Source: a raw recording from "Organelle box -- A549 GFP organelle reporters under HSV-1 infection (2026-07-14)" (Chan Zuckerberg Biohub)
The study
Live A549 human lung adenocarcinoma cells, each well carrying one GFP-tagged organelle marker, were left uninfected or infected with mCherry-tagged herpes simplex virus 1 (HSV-1) at MOI 3 and imaged on a spinning-disk confocal. For this marker there are 16 uninfected fields (wells A1, B1) and 32 infected fields (C1, D1).

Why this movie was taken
It is one uninfected control field, well B1, for comparison with infected wells; it was not chosen for any event. Top left: GFP-tagged NCLN, an endoplasmic reticulum marker (maximum projection, which may not span the cells' whole depth). Top right: label-free phase reconstructed from brightfield, one plane. Bottom left: the virus's mCherry channel, one plane; no virus was added to this well. Bottom right: Hoechst (DNA), one plane. Seven frames, 3 h apart, at 0 to 18 h after virus was added to the infected wells; 0.351 µm per pixel. Cells can move, divide or detach unseen between frames. Contrast is fixed, gamma 0.7, and the brightest parts can saturate. There is no correction for bleaching, drift or focus. Fields of one well may overlap.

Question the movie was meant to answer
Without virus, how do the NCLN-GFP signal, cell shape, cell cover and nuclei look over 18 h, and does anything change?

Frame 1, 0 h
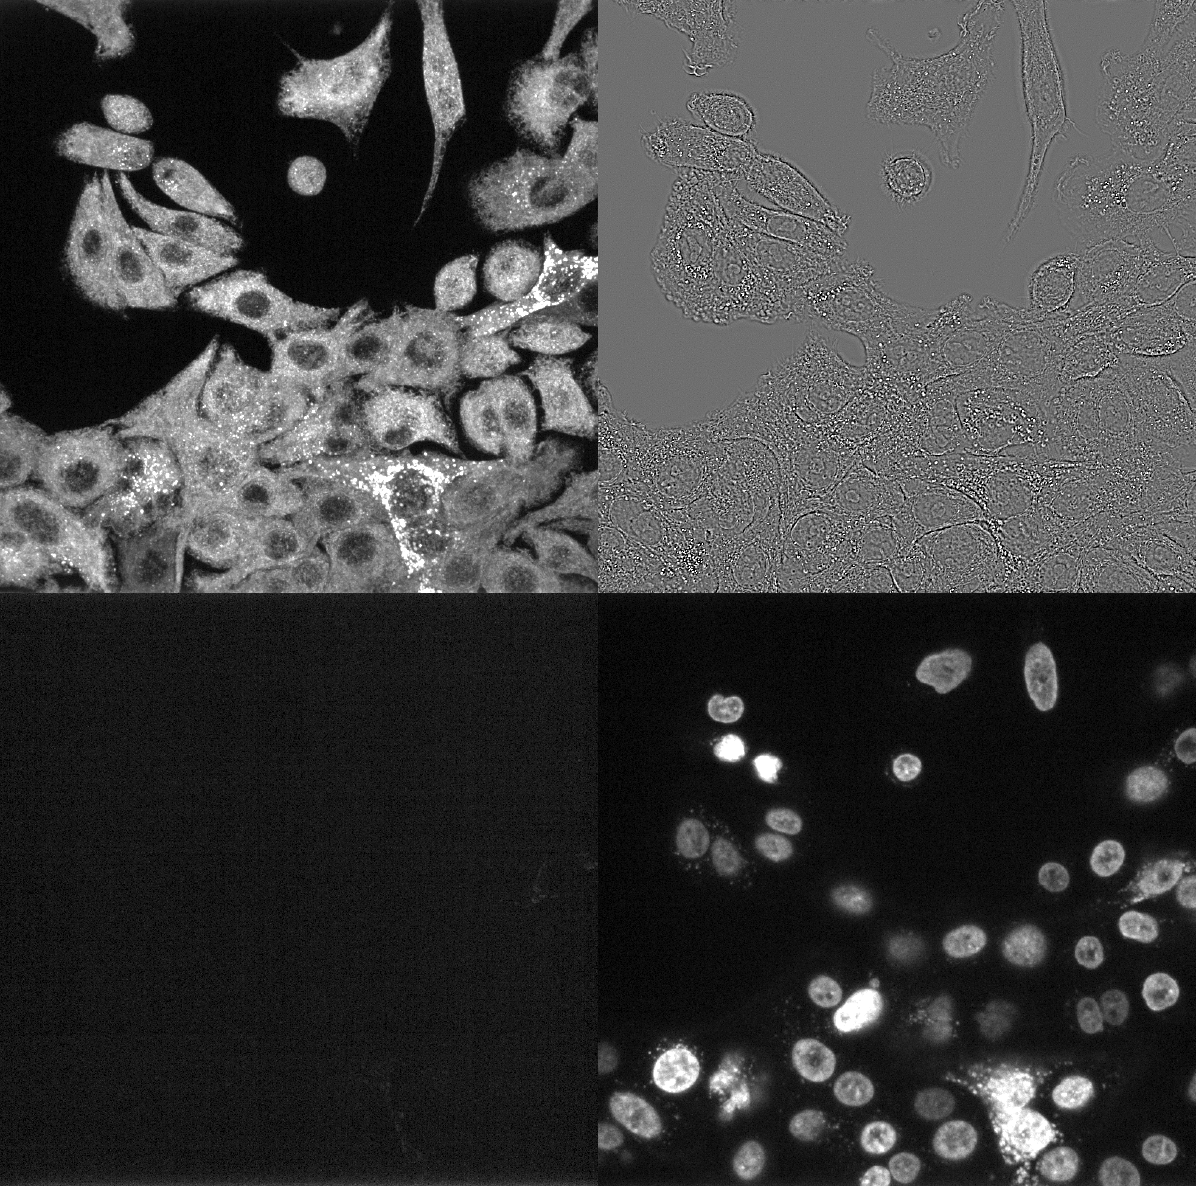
These are A549 cells, an epithelial line from the human lung that spreads into flat sheets, migrates into open space and divides roughly once a day in culture. Their GFP tag sits on NCLN (nicalin), an ER membrane protein known from other work to act with TMEM147 and NOMO at the translocon, where multi-pass membrane proteins are made (PMC7505659). The tag therefore reports the distribution of ER membrane. HSV-1 would take over nuclei and draw on ER and nuclear membranes; this virus-free well shows what 18 h of growth and imaging do alone.

At the start, the cells form a continuous sheet with a free edge, while a small island and scattered spread or elongated cells border open substrate. NCLN-GFP fills most cytoplasm and is dimmer over nuclei, as expected for an extended ER, though individual tubules are not resolved. Most nuclei are smooth ovals. One isolated cell is round. Two neighbouring island nuclei are compact and intensely Hoechst-stained, so those cells may be sisters just out of mitosis, or stressed. Toward the sheet's right, two small cells press together inside one rounded outline with nuclei touching across their shared border, probably also recent sisters.

A few cells hold bright granules in both the GFP and Hoechst channels, with faint traces in mCherry. This overlap suggests autofluorescent lysosomes or other storage bodies, or adherent debris, rather than rearranged ER. Otherwise mCherry is blank, consistent with no virus.

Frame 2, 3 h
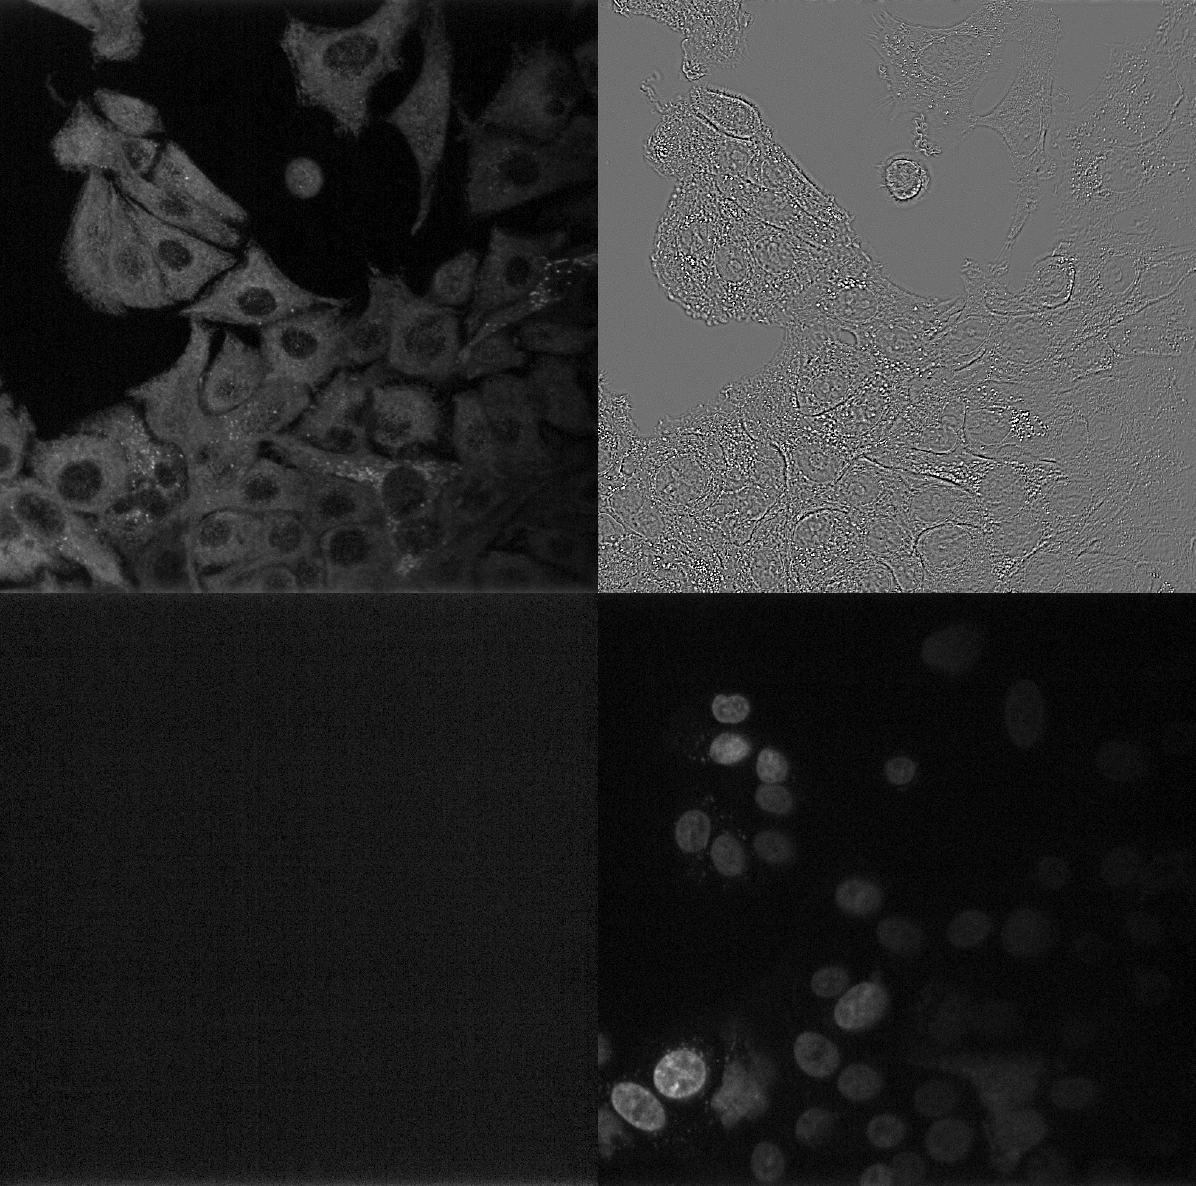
Over these 3 h the cells spread and tightened their contacts, as migrating epithelial cells do when they settle into a sheet. The island cells flatten against one another, gaps narrow within the sheet, and a rounded cell near the granular cell at the sheet's upper edge has become polygonal. The isolated cell stays round but keeps its place to within about 1 µm and bears fine spikes around its edge, so it is held to the substrate and has simply not spread. I see no clear division.

The two compact island nuclei are now larger and smooth, though still brighter than their neighbours. This argues against death and fits daughter nuclei decondensing, or cells that had not fully spread.

NCLN-GFP and Hoechst both dim strongly, most toward the lower right, where phase detail also weakens. This shared gradient points to an optical change, perhaps with bleaching, rather than loss of ER or DNA. The ER still fills the cytoplasm around darker nuclei, and granular cells keep some of their bright bodies. mCherry remains blank, and even its faint granule traces are lost.

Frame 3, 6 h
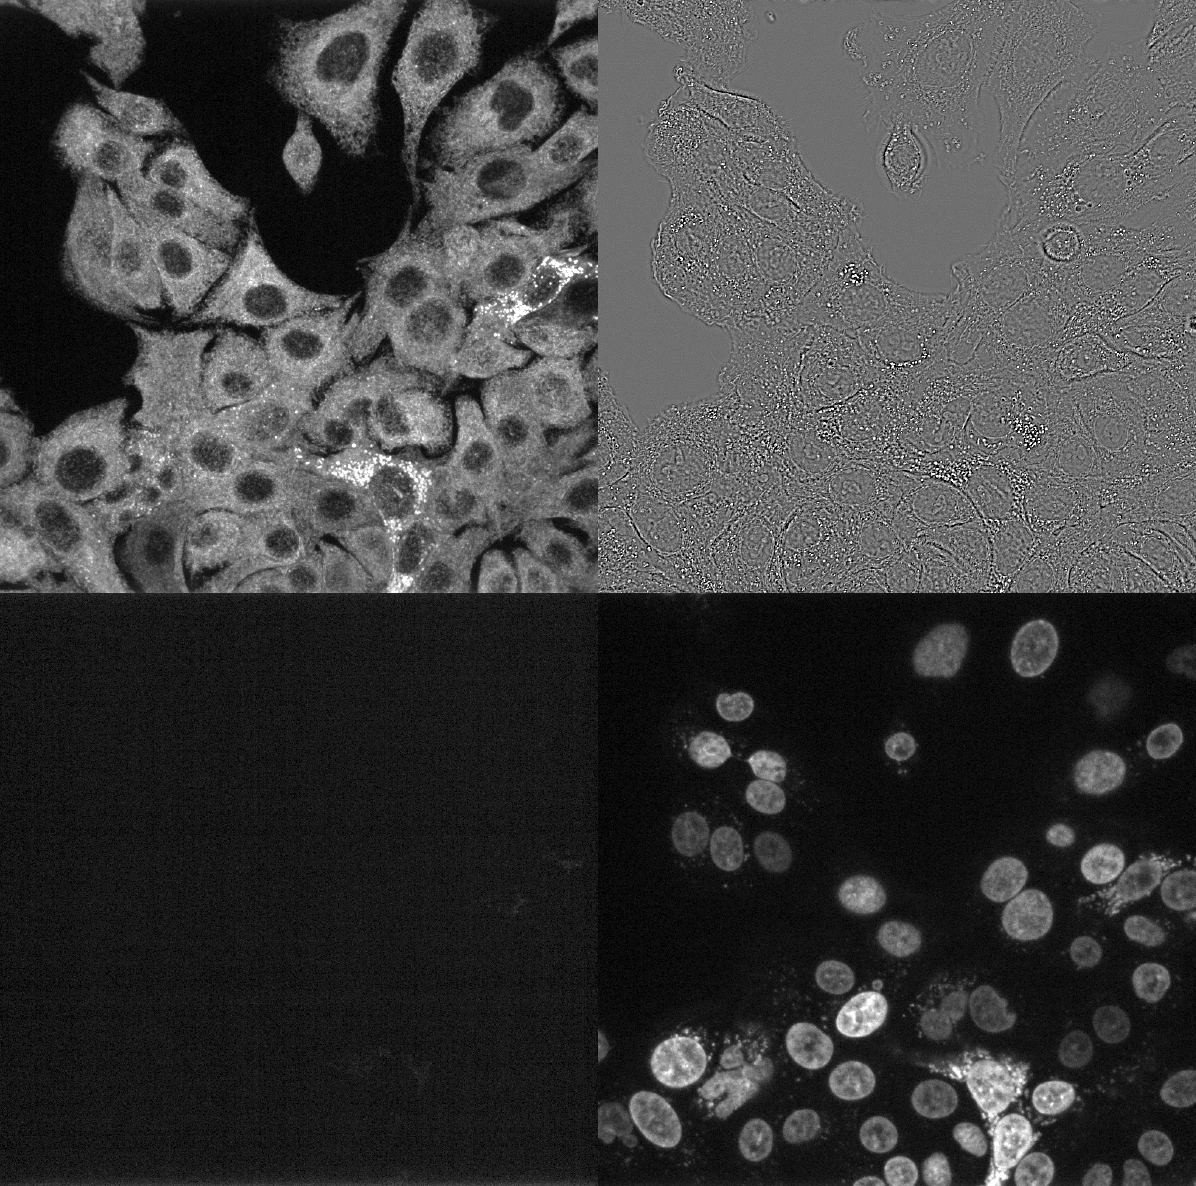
The cells keep spreading and linking up. The isolated round cell has become a spindle and sends a thin NCLN-GFP-filled process toward its spread neighbour, so it has begun to spread and make contact. The elongated cell beside that neighbour broadens, and adjoining cells narrow the gaps along the sheet's right side, where the two cells that were pressed together at 0 h have flattened and drawn apart. Near the granular cell at the upper edge, a cell is rounded with a small nucleus, perhaps loosening or preparing to divide; its Hoechst signal shows no mitotic figure.

Two island nuclei now taper toward each other, and a faint Hoechst thread spans the gap between their tips. This is probably a chromatin bridge between sister cells, though no division was seen.

NCLN-GFP and Hoechst recover together, and phase detail returns, so the 3 h dimming was mainly optical rather than bleaching. The ER again fills the cytoplasm around mostly smooth, oval nuclei, and the voids look darker as cells flatten; one spread cell near the open gap has a kidney-shaped nucleus. The granules again shine in GFP and Hoechst, with faint mCherry only there, which supports autofluorescence over virus.

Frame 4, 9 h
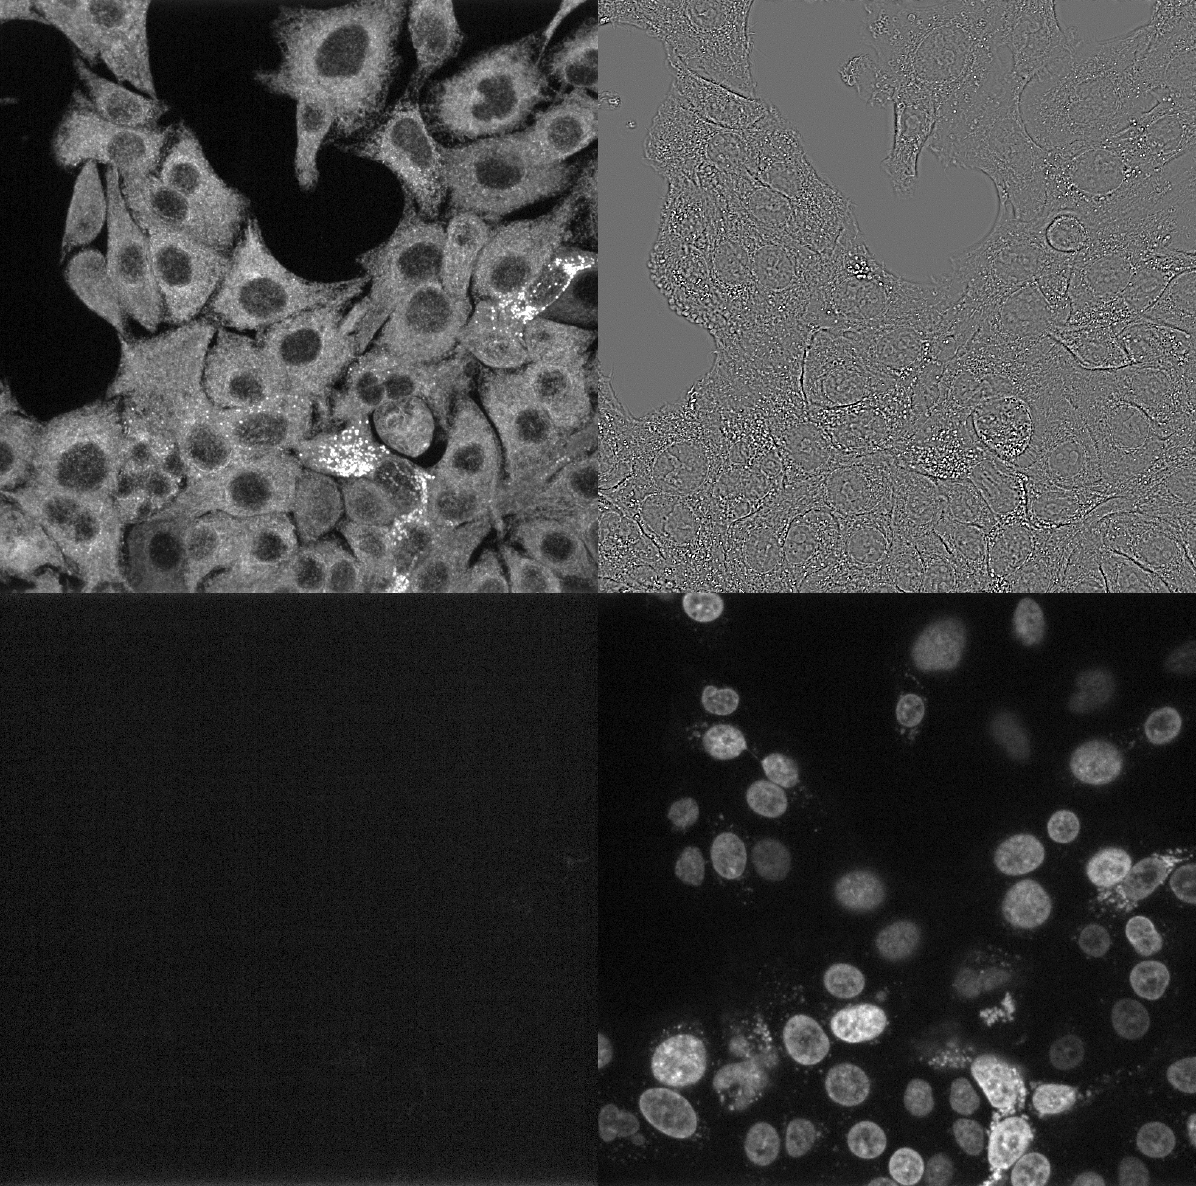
The cells are now dividing, so this sheet is growing as well as spreading. Beside the lower granular cell, a cell has rounded up in mitosis: its DNA is condensed into an irregular chromosome mass, probably prometaphase, and NCLN-GFP fills the cell without a clear nuclear void, as expected once the nuclear envelope opens. On the island's outer edge, one cell and nucleus are replaced by two small cells with smaller nuclei, most likely daughters of a division completed between frames. A similar pair replaces one cell below the mitotic cell. The elongated cell at the open gap may also have divided, but migration could explain its two successors.

The tapered island nuclei remain joined by a fine Hoechst thread, strengthening the chromatin-bridge reading; in other human cells such bridges hold daughter nuclei under tension and deform them (PMC12528419). The rounded cell at the upper edge keeps a small, round interphase nucleus, so its rounding is not yet mitosis. The spindle cell has joined its spread neighbour, trailing a process into open space. Interphase ER looks unchanged, and mCherry remains blank except for faint traces at the granules.

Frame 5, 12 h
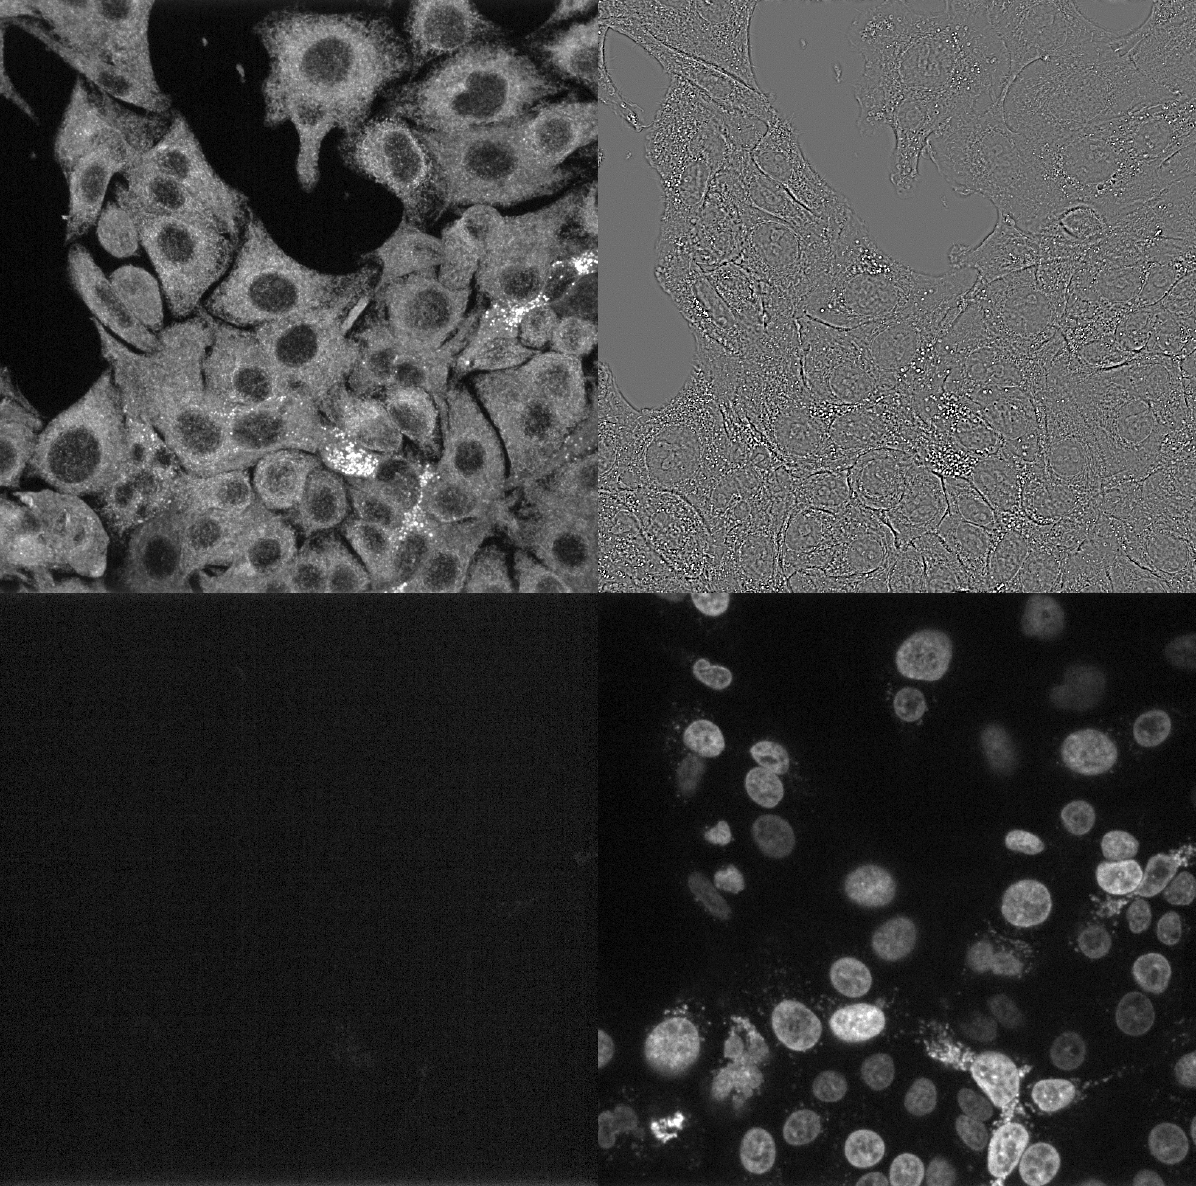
The sheet is now in steady proliferation. The cell in mitosis at 9 h has divided: two small, dim nuclei replace its chromosome mass, and NCLN-GFP is excluded from at least one of them again, so the ER has returned outside a re-formed nuclear envelope. At the sheet's lower left, a large interphase nucleus has become a bright, irregular chromosome mass in a rounded cell without a clear nuclear void. In the island, two small, irregular nuclei in compact cells replace one oval nucleus, fitting freshly separated daughters still decondensing; the outer pair from 9 h has flattened into elongated cells. Similar small pairs in the lower sheet and at its right suggest further unseen divisions.

The Hoechst thread is gone and its two nuclei look rounder, so the presumed bridge probably broke or resolved, though it could lie outside the plane. The rounded upper-edge cell keeps one interphase nucleus and looks flatter. Interphase ER is unchanged, and mCherry shows only faint granules.

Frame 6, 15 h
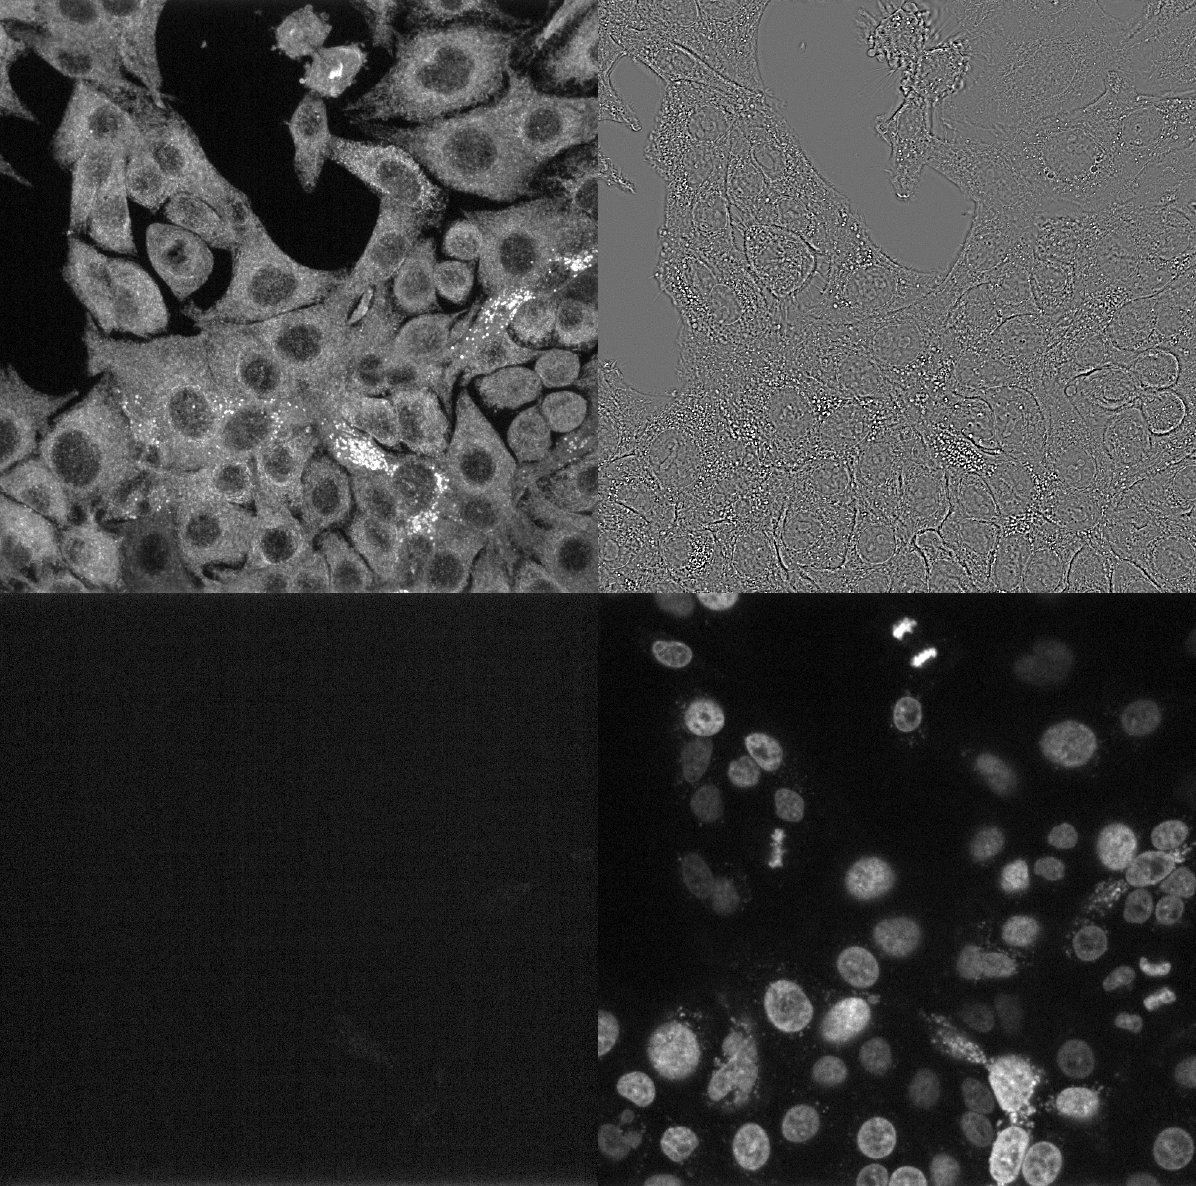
Division has become the dominant activity, with cells caught at several stages of mitosis. The large spread cell in the open gap has rounded up and is splitting: two saturated Hoechst bars face each other in two small cells, fitting late anaphase or telophase. Each daughter has an NCLN-GFP streak on the pole-facing side of its chromosomes, bright in one and faint in the other, probably ER gathered near the spindle pole, as in other dividing animal cells (PMC6713755). Small blebs stud their edges and retraction fibres reach the substrate; blebbing is a known consequence of a softened polar cortex in anaphase (PMC8065111). In the island, an oval nucleus has become a narrow metaphase plate in a rounded cell. At the sheet's right, another pair of curved chromosome masses is separating beside two small, newly formed nuclei, probably from a slightly earlier division.

The lower-left cell that was in mitosis at 12 h now gives two smooth nuclei in separate, spreading cells, so it completed division. Near the upper edge, small round cells crowd the rounded cell's place and a large nucleus beside it has been replaced by smaller ones, so cells there have divided, though 3 h gaps hide which daughters are whose.

A neighbouring cell has extended across the gap toward the small spindle cell. Interphase ER is unchanged, and mCherry still shows only faint granules.

